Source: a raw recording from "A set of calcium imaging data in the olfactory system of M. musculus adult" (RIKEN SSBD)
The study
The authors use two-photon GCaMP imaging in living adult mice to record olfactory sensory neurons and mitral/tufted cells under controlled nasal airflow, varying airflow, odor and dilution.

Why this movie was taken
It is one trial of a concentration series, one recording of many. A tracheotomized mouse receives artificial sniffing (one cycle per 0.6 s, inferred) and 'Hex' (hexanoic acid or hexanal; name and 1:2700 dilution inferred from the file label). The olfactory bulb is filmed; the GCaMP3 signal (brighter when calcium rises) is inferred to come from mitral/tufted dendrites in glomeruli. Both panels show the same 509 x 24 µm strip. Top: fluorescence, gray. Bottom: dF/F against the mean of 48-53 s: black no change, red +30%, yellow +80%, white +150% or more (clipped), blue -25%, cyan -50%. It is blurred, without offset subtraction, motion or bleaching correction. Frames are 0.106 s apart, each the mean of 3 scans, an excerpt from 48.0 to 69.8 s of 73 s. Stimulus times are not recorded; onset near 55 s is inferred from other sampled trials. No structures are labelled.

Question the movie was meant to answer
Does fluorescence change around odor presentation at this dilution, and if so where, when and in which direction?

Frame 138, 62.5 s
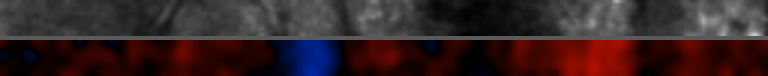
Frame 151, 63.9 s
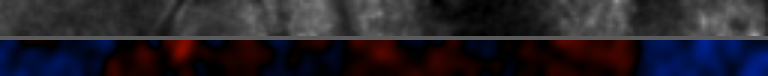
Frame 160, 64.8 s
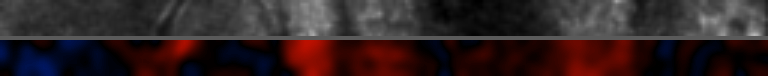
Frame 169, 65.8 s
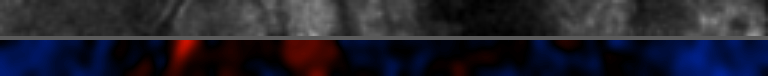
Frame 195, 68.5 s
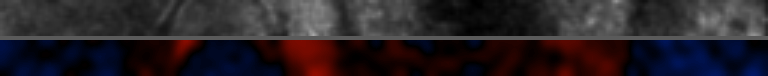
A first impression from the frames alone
The most strongly excited region loses its airflow rhythm for seconds after odor, while other patches gain theirs. Frames: before odor this neuropil swung with the sniff, reaching about 13% at 54.1 s. After its response decays by 62.5 s it stays about 2-7% low in nearly every sampled phase, with only a weak rise at 69.1-69.2 s, although the narrow unit, its neighbour and the farther patch swing visibly. The notes treat this mainly as a low baseline, drift or bleaching, but lost rhythm is a separate observation that a slow offset change does not produce. Established: in mouse sensory neurons, odor and airflow responses share parts of the same cAMP transduction cascade. Inference: prolonged odor drive may have adapted the same axons' airflow response, leaving a receptor-specific negative after-effect; presynaptic inhibition is an alternative. This bears directly on a study of airflow and odor.

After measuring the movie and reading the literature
Odor-excited patch briefly stops following the sniff
In one recording of a mouse olfactory bulb, the patch that a smell excited most nearly stopped pulsing with the artificial sniffs for about five seconds after the smell's response faded and then partly recovered; across three recordings this happened in only 4 of 12 strongly excited patches, and the cause is untested.

First, what cannot be tested here: cause, repeatability of each condition (one trial each), and behaviour without odor. The predicted link between excitation strength and rhythm loss was tested and failed.

Before odor, most of this bulb strip brightens and dims with the artificial sniff at 1.67 Hz. The left region, which odor excites most (+421%), swings by 7.4-9.6%. As its excitation ends near 62.5 s the swing drops to 1.1%, then climbs to 2.4% and 4.7%. It is below half of normal from about 62.2 to 68.6 s. The outer 100 µm behave alike and the separately rendered dF/F panel agrees. Motion is negligible and other patches keep pulsing in the same frames, so the loss is real in this trial. Averaging and excerpting cannot create it, though the excerpt hides full recovery.

Two parts of the first reading need correction. The low baseline and lost rhythm are largely one event: the sniff peaks disappear and fluorescence rests slightly below its former trough. And other patches do not generally gain rhythm; one of six does in the later windows.

Counting every patch in three trials narrows the claim. Of 12 strongly excited patch-trials, 4 lose rhythm for seconds, 4 dip briefly and 4 show no loss at response end. None of 9 weakly or not excited ones shows the seconds-long loss. Three of the four long losses occur with butyric acid, in patches other than the left region; P3 there falls from 11% to 1.4% and recovers to 4.5%. With 'Hex' nine times stronger, the left region dips briefly and then pulses about twice as strongly as before. Neither peak nor late response predicts the outcome (rho -0.15, -0.01). Post-odor level does (0.82), but partly by construction.

I favour post-excitatory suppression of sniff-evoked activity in some excited patches (about 60%). P2 and P3 lose rhythm and fall below baseline during odor without excitation, so own excitation is not required for such suppression, and a suppressed state of other origin stays possible. Sensory adaptation, presynaptic and bulbar inhibition are not separated.

The nearest opened paper reports reduced glomerular odor responses after prolonged odor, attributed to the periphery (PMC4585128); another assigns adaptation partly to the bulb (PMC8474650). One finding does not favour my reading: suppression was rare in glomeruli with excitatory input (PMC8059884). What is left as new is loss of the odor-free sniff rhythm for seconds. The likely source paper (Iwata et al. 2017) could not be read. Repeated and odor-free trials, and axon imaging with known odor offset, would decide.

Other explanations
1. Adaptation of the sensory neurons' airflow response (first reader's inference): about 25%, within the class. For: gradual recovery; seconds-long loss seen only in excited patches. Against: reversed outcome at Hex 1:300 and no correlation with response size; residual odor could mask it. No axon recording.
2. Bulbar or presynaptic inhibition, or afterhyperpolarisation: about 35%, within the class. For: P2 and P3 lose rhythm and sink below baseline during odor without excitation, though receptor-level inhibition could also do this. No direct test.
3. Suppressed state unrelated to the patch's own excitation (lateral inhibition, slow odor effect): about 15%. For: rhythm follows post-odor level (rho 0.82), not excitation. Against: 0 of 9 weakly excited patch-trials show the seconds-long loss.
4. GCaMP3 nonlinearity at low calcium: about 10% as sole cause. Against: troughs only about 3% lower than before, and rhythm recovers to 4.7% while troughs are still -11.9%.
5. Spontaneous drift: about 10%. Left-region rhythm differs between trials (2.5% before Bua, 8-9% before Hex), but never nears 1-2% within the Hex pre-odor windows, and loss starts as the response ends. With no odor-free trial it cannot be excluded.
6. Out-of-phase residual odor response: about 4%; phase differs by about 78 degrees, not 180.
7. Motion, bleaching, scan or pump failure: about 1%.

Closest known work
Nearest opened: PMC4585128 (passages read): M/T GCaMP2 glomerular odor responses reduced to about 70% one minute after 30 s odor, recovering by about 6 min, attributed to reduced peripheral input. Same: glomerular aftereffect of odor. Left as new: the odor-free sniff rhythm itself falls, patch by patch, for seconds.
PMC8474650 (passages read): M/T output adapts to repeated 3-s odors while sensory input is relatively stable, favouring a bulbar locus. Differs: odor test pulses.
PMC8059884 (passages read): M/T suppression often accompanies reduced glutamate input; sensory adaptation, receptor inhibition or loss of ongoing drive offered as causes. Differs: during odor. It also reports that suppression was rarely seen in glomeruli showing excitatory glutamate signals, which does not favour my reading.
PMC7378796 (passages read): sniff-locking of sensory, mitral and tufted neurons; no post-odor loss in the passages seen.
PMC3610170 (passages read): sniff-triggered M/T transients with habituation during odor.
PMC5179112 (abstract opening only): respiration-linked inhibition quiets M/T cells.
Patterson et al. 2013, on odor 'afterimages': title recalled, searched, not found or read; a lead only.

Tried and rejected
Duplicate frames, sniff-band motion, off-frequency controls, sub-bins and agreement of both panels: none explains the loss. Processing: 3-scan averaging (0.106 s) gives nearly six frames per 0.6-s sniff and is constant through the movie, and there is no spatial projection step described beyond smoothing and region averaging, so these cannot selectively remove one patch's rhythm after odor. The excerpt ends at 69.8 s, so full recovery is unseen and the apparent duration is cut. Smoothing and 8-bit video blur region borders only; saturation reaches at most about 2% of pixels in any frame. Rejected: dose-ordered adaptation in simple form (Hex 1:300). Rejected, having been in my first draft: late sustained drive predicting the loss; N1 and the unit in Bua100 lost rhythm after late responses of only 7-10%, and rho is -0.01. Rejected: a fixed property of the left region.

